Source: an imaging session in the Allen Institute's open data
# Interneurons that the pictures hold down: inhibition in the visual cortex of a running mouse in training

For an hour a mouse watched photographs flash on a screen. Then the photographs ended, and within three seconds a third of the inhibitory neurons recorded in its primary visual cortex rose to levels they had rarely reached during the task. The mouse went on running as before. The stream of pictures had apparently been keeping these cells down.

One of the eight photographs was poor at doing so. Each time it came round, the inhibitory network slid part of the way towards its blank-screen condition and stayed there until the picture changed. The network's slow waves of activity look like swings of arousal, yet the picture on the screen predicts a third of their variance, four times as much as running does. In this patch of cortex, what is being shown helps decide which interneurons are at work.

## The circuit and the experiment

Other work divides cortical interneurons into a few families. Parvalbumin (PV) cells inhibit the cell bodies of excitatory neurons, and somatostatin (SST) cells inhibit their dendrites. VIP cells, which are small and concentrated in the upper layers, mainly inhibit SST cells and are inhibited by them in return. Further types populate layer 1. The balance among the families sets how strongly the cortex answers its inputs.

In this four-month-old female mouse, all the families could express the calcium indicator jGCaMP8s, and nothing in the recording labels them. Every family name attached to a cell below is therefore a guess. Eight planes, 400 µm wide and 34 to 326 µm deep, were imaged about 11 times a second. They held 488 cell bodies with usable signals, after removal of likely double counts. Activity is given as percent fluorescence above baseline, or in units of each cell's own standard deviation during the task (SD).

The mouse was still in training on a change-detection task. A photograph appeared for a quarter of a second, every 0.75 s, typically 15 times over. Then another took its place, and a lick within 0.75 s earned water. Premature licks, which ended 53% of trials, postponed the change. None of the 4,808 flashes was omitted. About 20 s without pictures, presumably a grey screen, preceded and followed the task. The mouse ran for 84% of the hour, at a median speed of 38 cm/s overall, and usually braked before it licked.

## A blank screen releases interneurons in the upper layers

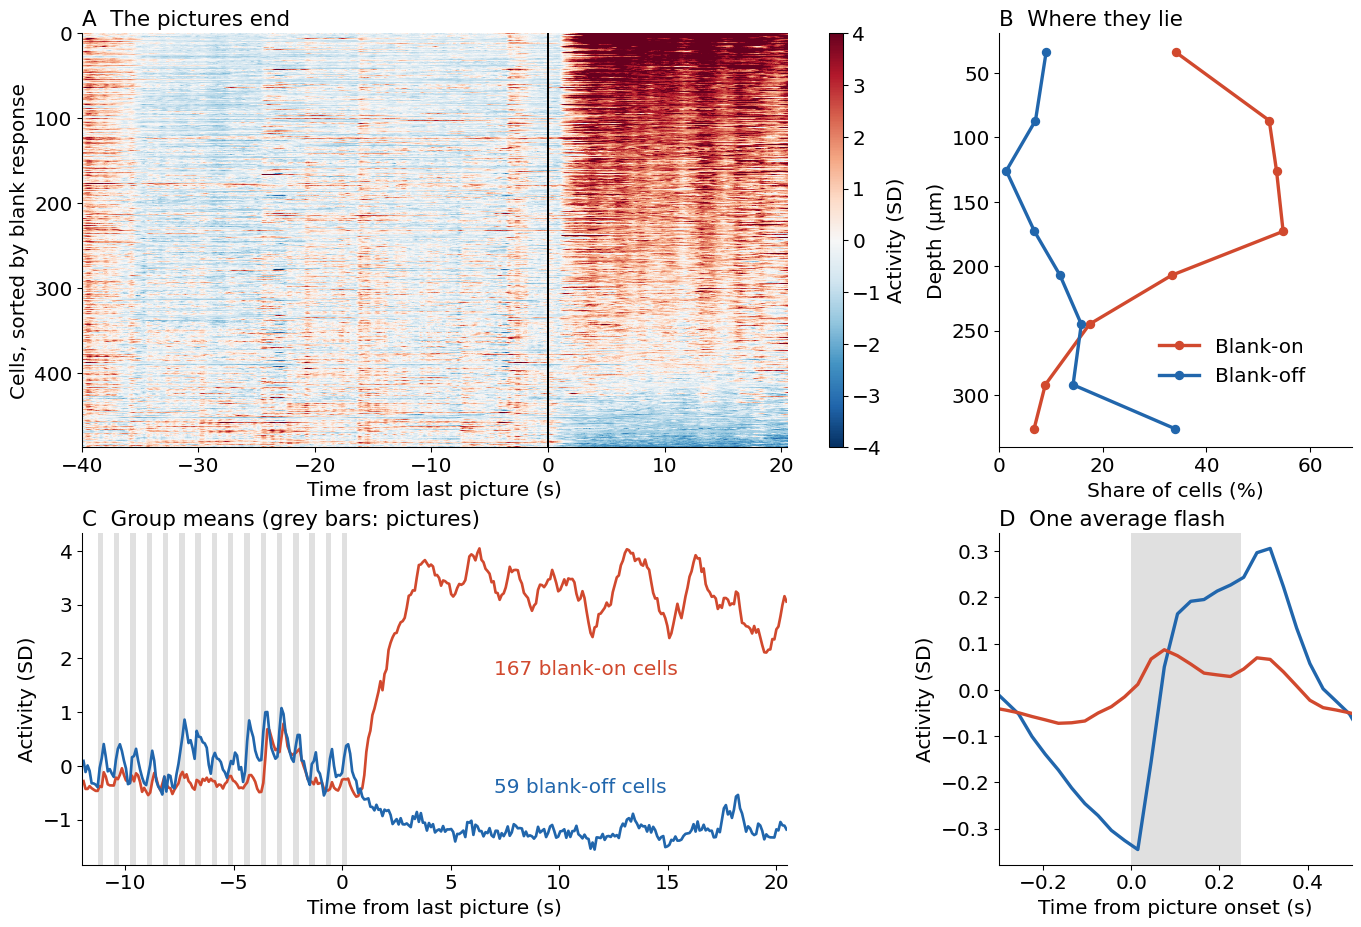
When the pictures ended, 58% of the cells rose above their usual range for a stretch of that length, and 9% fell below it (panel A). The responses form a continuum, but its two ends are worth naming. The 167 "blank-on" cells rose more than 2 SD above their task average, from a median of 23% above baseline to 127%. The 59 "blank-off" cells fell by more than 0.5 SD. Blank-on cells were halfway up 1.8 s after the last flash began, and were still high when recording stopped (panel C).

The two groups occupy different depths (panel B). Blank-on cells made up 52–55% of interneurons between 87 and 173 µm, but only 7% at 326 µm. Blank-off cells made up at most 7% at those upper depths and 34% in the deepest plane. Blank-on cell bodies were smaller, 12.1 against 14.7 µm across, but mostly because upper cells are smaller. Within a plane the gap was about 1 µm, and blank-on cells were no smaller than their neighbours as a whole.

The closing blank happened once, but cells ranked similarly in the opening one (correlation 0.58). There, blank-on cells stood only 0.7 SD above their task average, against 3.3 SD at the close, so rebound or surprise at the broken rhythm may add to the closing surge. Running does not explain it: speed was 35 cm/s, against a task mean of 33. Nor does the glow of surrounding axons and dendrites. That background brightened by 10–12%, while the uncorrected signal rose 48% in blank-on cells and fell 5% in blank-off cells.

Depth and behaviour suggest that many blank-on cells are VIP cells and many blank-off cells are SST cells. In labelled animals, high contrast suppresses VIP cells below their spontaneous level, and SST cells have the complementary contrast preference (Millman et al., 2020, eLife). A rarer family, the Sncg cells, is also suppressed by visual stimuli (Bugeon et al., 2022, Nature) and could be among the blank-on group. A plausible mechanism is that pictures drive SST cells, whose inhibition keeps the others down.

## Within each flash, blank-on cells peak first

Over a single flash the two groups differ in timing but are not opposed: both were more active during the picture than late in the gap (panel D above). Blank-off cells jumped when a picture appeared, typically peaked at about 0.29 s, just after it vanished, and decayed through the gap. Their median swing was 17% of baseline fluorescence. Blank-on cells swung by only 6%. About 60% peaked within roughly 0.1 s of onset and then sagged, while a third peaked with the blank-off cells. The suppression by pictures therefore shows mainly in the level held over seconds.

Many cells began to climb before the picture arrived. In 84, activity rose during the last 0.2 s of the gap, with or without correction for background. These included 30% of blank-on cells and just one blank-off cell. They made up 32% of cells in the upper three planes and 7% in the lower three.

VIP cells in trained mice ramp up between familiar pictures, and further still when one is omitted, whereas novel pictures drive them (Garrett et al., 2020, eLife). Here a similar ramp is already present during training. It need not be a prediction of the next flash. A cell recovering from inhibition would climb in the same way, and each flash may simply interrupt the rise that the closing blank allowed to finish. With a fixed rhythm, the two accounts cannot be separated.

## One photograph acts as a partial blank

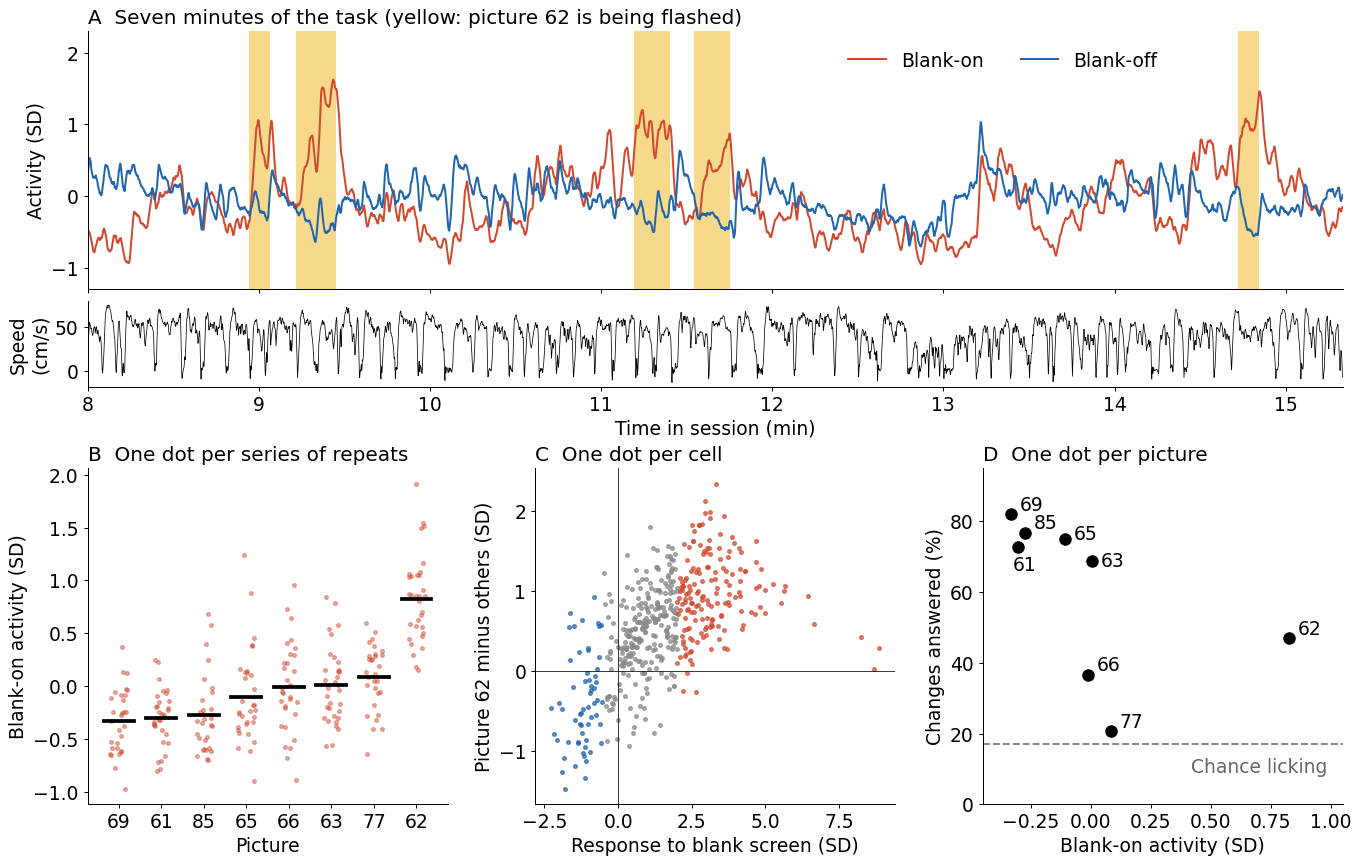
Interneurons are expected to pool many inputs and to have mild preferences. Yet 284 of the 488 cells (58%) were most active during the same photograph, number 62 in the stimulus catalogue. An even split would give 12.5%. Among blank-on cells the share was 83%. Their median activity was 48% above baseline during repeats of this picture and 20% during the others (panels A and B). Blank-off cells went the other way, from 16% down to 7%, although that fall shows only after the brightening background is subtracted.

Cell by cell, the effect of picture 62 resembled the effect of the blank screen (correlation 0.60, panel C). Both groups moved about 30% of the way to their closing-blank levels. No other picture pushed the network in that direction.

The effect was dependable over the picture's 32 appearances, and none of 2,000 shuffles of the picture labels came close to it. Blank-on cells gained 1.0, 1.0 and 0.9 SD in successive thirds of the session. The mouse ran at 37 cm/s during this picture and during the rest. The gain was still 0.7 SD after changes that drew neither lick nor reward.

Blank-off cells showed most of their deficit on the first flash. Blank-on cells needed two or three flashes to get halfway up, and about four to get halfway down afterwards. That order fits release from inhibition, but slow calcium clearance in blank-on cells could produce the same lag.

The blank-on average tracked the largest pattern the interneurons shared, which carried 31% of their flash-to-flash variance. In held-out stretches of the session, the current and recent pictures predicted 33% of the variance of that average, and running predicted 8%. Picture 62 gave blank-off cells their weakest flash response, and one guess is that it has little contrast in the part of the visual field that this patch sees. The pictures themselves were not available to check.

A simple seesaw is not the whole story. Pictures and measured behaviour together left 63% of the blank-on variance unexplained. Mutual inhibition alone would make the two groups' unexplained fluctuations opposed, yet they were weakly positively correlated (0.25, falling to about zero with stronger background subtraction). A common drive, perhaps arousal, may lift both groups while the picture tilts the balance. There was no pupil or gaze record with which to test this.

## Brief stops suppress most interneurons, some deep ones hardest

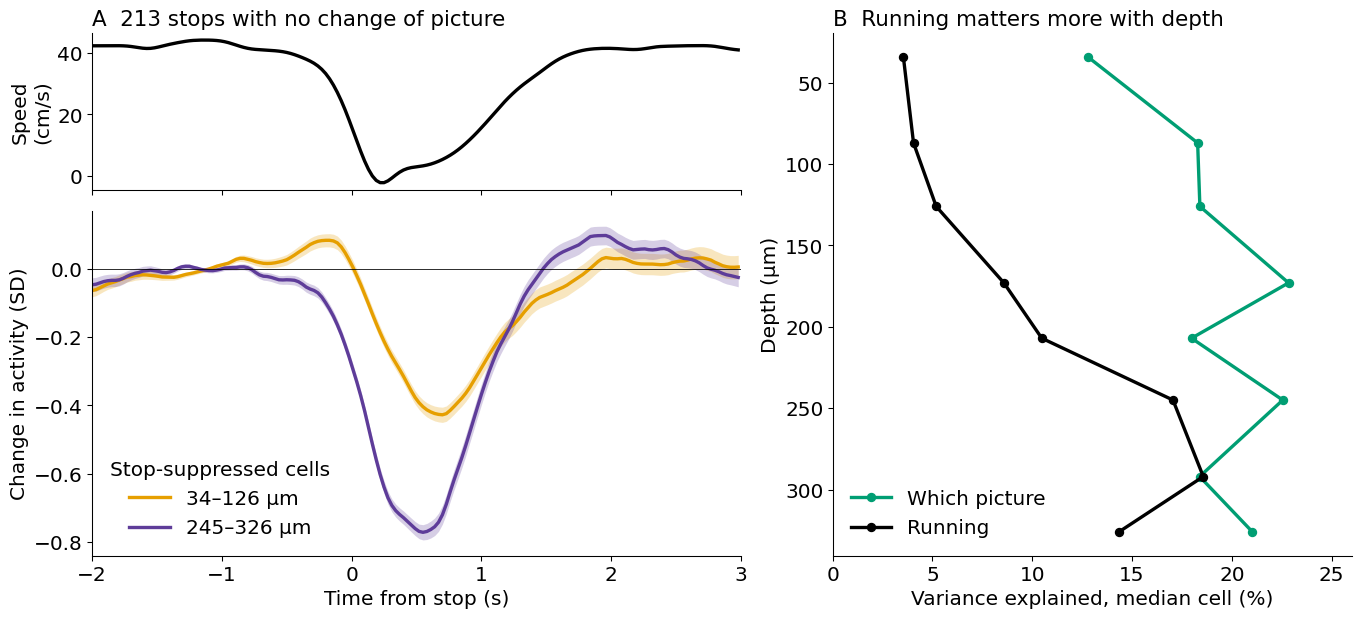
The mouse made 213 abrupt stops, each lasting about a second, when the picture had not changed. These suppressed 275 cells (56%), where randomly shifted stop times gave fewer than one affected cell. Activity followed speed down with a lag of about 0.2 s and recovered as running resumed. Most stops included a lick, but the 35 without one produced nearly the same pattern across cells (correlation 0.87).

The share of suppressed cells was the same in the upper and lower three planes, but the deep ones fell about twice as far: 16% of baseline fluorescence against 9% (panel A). Averaged over all cells the two depths were much closer, 7% against 6%, because more deep cells appeared to rise. Running predicted 4% of the variance of the median upper cell and 15% of that of the median deep cell. Picture identity predicted a more even 17% and 20% (panel B). A cell's response to stopping said almost nothing about its response to the blank (correlation 0.10), so movement and picture content act on the network along largely separate lines.

VIP cells are the best-known running cells, so the weaker effect near the surface is a surprise. Running does, however, raise activity in PV and SST cells as well during visual stimulation (Pakan et al., 2016, eLife). The deep cells may be following a fast, movement-linked excitatory input, while the upper cells follow slower signals that a one-second stop barely interrupts. In keeping with this, upper and deep cells fell about equally (0.4 and 0.5 SD) once a halt outlasted two seconds.

In all, 83 cells appeared to be excited by stopping, but only 21 were so without background correction. The background itself dims by about 6% at a stop, so many of the others may be artefacts. Some contribution from brain movement also cannot be excluded.

## A change doubles the response, whether or not the mouse acts

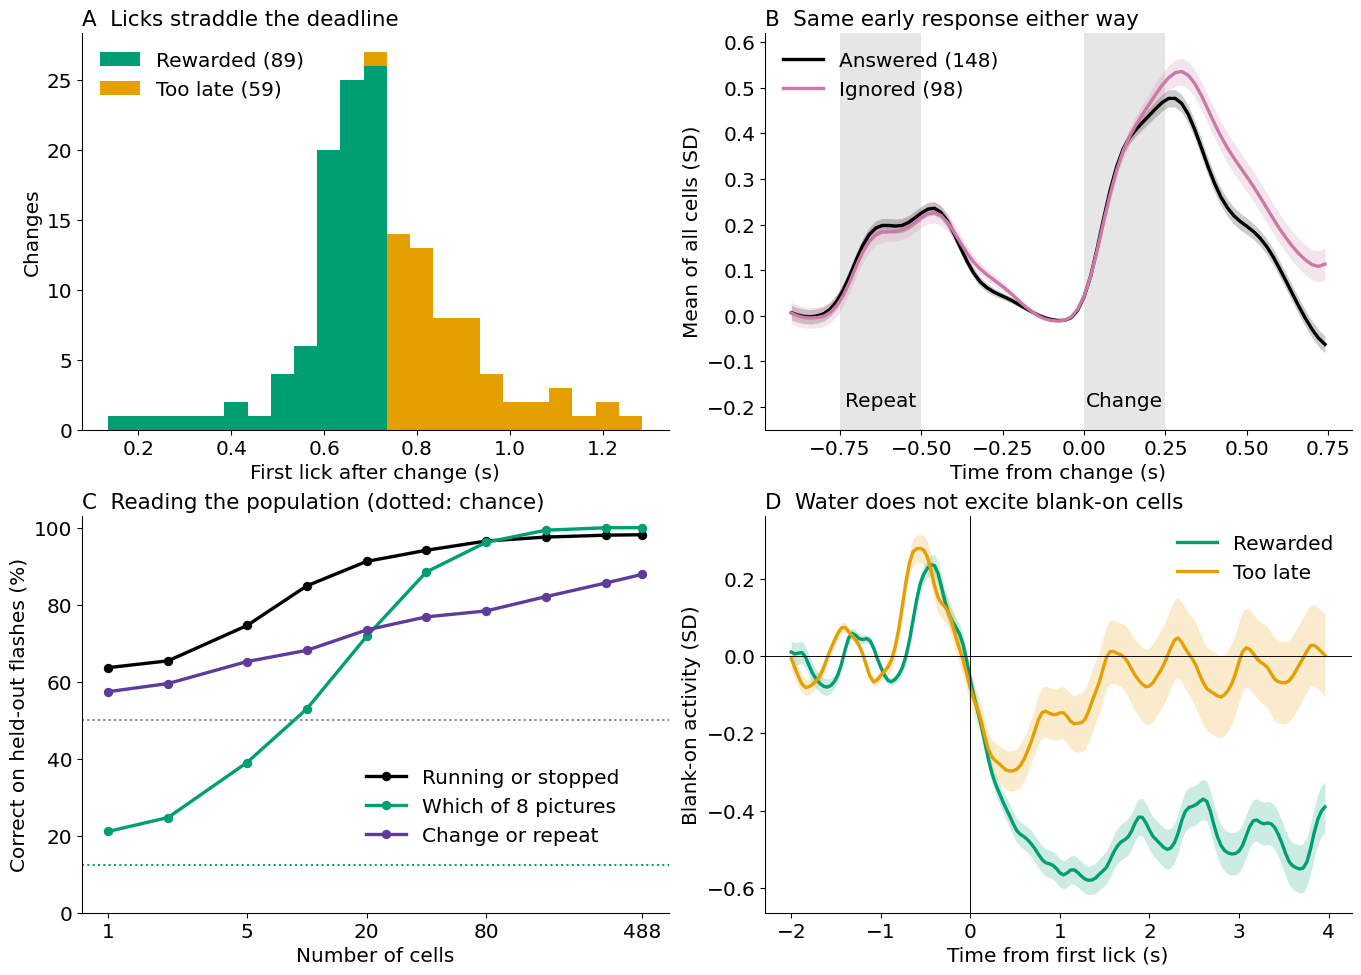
By the task's scoring this mouse was poor, earning water on 89 of 246 changes (36%). Over a third of the failures were late licks. It licked within 1.25 s of 148 changes (60%, here called answered), against 17% of comparable repeats, but its median lick came at 0.71 s, almost on the deadline (panel A). Faster running meant later licks. In the slowest-running third of answered trials 76% of licks were in time, and in the fastest third 45%.

A new picture doubled the interneurons' average response, from 0.21 to 0.43 SD. The increase was significant in 69% of cells, including similar shares of blank-on and blank-off cells, while 3% responded less. The pictures thus do more than suppress blank-on cells: a new one briefly excites them. The doubling also occurred on 56 changes that the mouse ran straight through, and it was gone by the next flash. Its probable source is a fresh, unadapted set of excitatory inputs.

In the first 0.2 s, answered and ignored changes evoked the same response, 0.36 SD in both cases, with any difference bounded to about ±0.04 (panel B). Activity then fell lower on answered trials, as expected from braking. The population identified the new picture on 98% of ignored changes. Its activity just before a change did forecast the answer (0.70, on a scale where 0.5 is chance). But the mouse's recent running, licking and rewards forecast it about as well, and little remained once they were allowed for (0.55). When the mouse ignored a change, this patch had nearly always registered the new picture.

The identity of the new picture mattered greatly to the mouse, which answered between 21% and 82% of changes depending on it. Pictures that left blank-on cells more active were answered less often (rank correlation −0.81; panel D of the second figure). The relation held long after any reward, but weakened to −0.45 when activity was taken only from answered series, and it rests on eight pictures. Weak visual drive does not explain it: the most ignored picture, number 77, evoked some of the largest flash responses.

## Water does not excite the VIP-like cells as a group

The mouse's lateness supplies a natural control for reward. On 76 trials it braked, licked shortly before the deadline and got water. On 49 it did the same shortly after the deadline and got nothing.

Reward activates most VIP cells across the cortex in mice learning an auditory task, though more slowly in visual cortex (Szadai et al., 2022, eLife). The blank-on average showed no such response (panel D above). In the first half second, with picture, lick timing and prior activity allowed for, water changed it by −0.05 ± 0.11 SD (95% interval). Between one and two seconds it lay 0.33 SD below its level on unrewarded trials; the plotted, unadjusted averages lie further apart. Over the first second, 200 or more cells were lower after water and about 30–110 were higher, depending on how trials were matched. Most of the latter also appeared to rise at ordinary stops.

The later pattern across cells closely matched that of an ordinary stop (correlation 0.88). A rewarded mouse stays to drink, while an unrewarded one runs on, and allowing for speed removed half or more of the gap. A slow reward signal could therefore be hidden under the effect of standing still. The water may also have been too well expected to evoke one, or the blank-on group may not be the VIP cells that carry it.

## The inhibitory code is dense and easy to read

These cells seldom fall silent. Each photograph evoked a rise in 54–82% of them, and a third or more responded to all eight. On a sparseness scale from 0 (equal activity for every picture) to 1 (activity for only one), the median cell scored 0.22, and only 1% exceeded 0.5, counting ongoing as well as evoked activity. Large calcium transients, at least four times the noise, occurred about four times a minute in the median cell and lasted about 1.1 s. They rode on continuously varying activity and probably reflect bursts rather than single spikes.

The preferences, though broad, were reliable. Activity depended on the picture in 99% of cells, and in 93% with picture 62 left out. From a single held-out flash, 20 randomly chosen cells identified the picture 72% of the time and 80 cells 96% of the time, against 12.5% by chance (panel C above). Twenty blank-off cells reached 92% and twenty blank-on cells 62%. Much of this signal persists between repeats: 20 cells scored 71% in the gap before a flash, but 53% from their response to a picture's first showing.

Ten cells told running from standing with 85% accuracy. Telling a change from a repeat within the first 0.2 s was harder: 73% with 20 cells and 88% with all of them, against 50% by chance. Each interneuron probably sums a somewhat different sample of selective excitatory neighbours. That would leave small but stable biases, which a few dozen cells turn into an accurate code.

## What this suggests

In this one session, many deeper interneurons followed each flash and each stop closely, while many upper cells were most active when the pictures ended. If the latter are VIP cells, the circuit would loosen dendritic inhibition when its input is weak and restore it when the input is strong, as models of contrast gain propose (Millman et al., 2020). Excitatory cells were not recorded, so that consequence remains a guess. What the session does show is that swapping one ordinary photograph for another can rearrange the inhibitory network for many seconds, with no change in running speed.

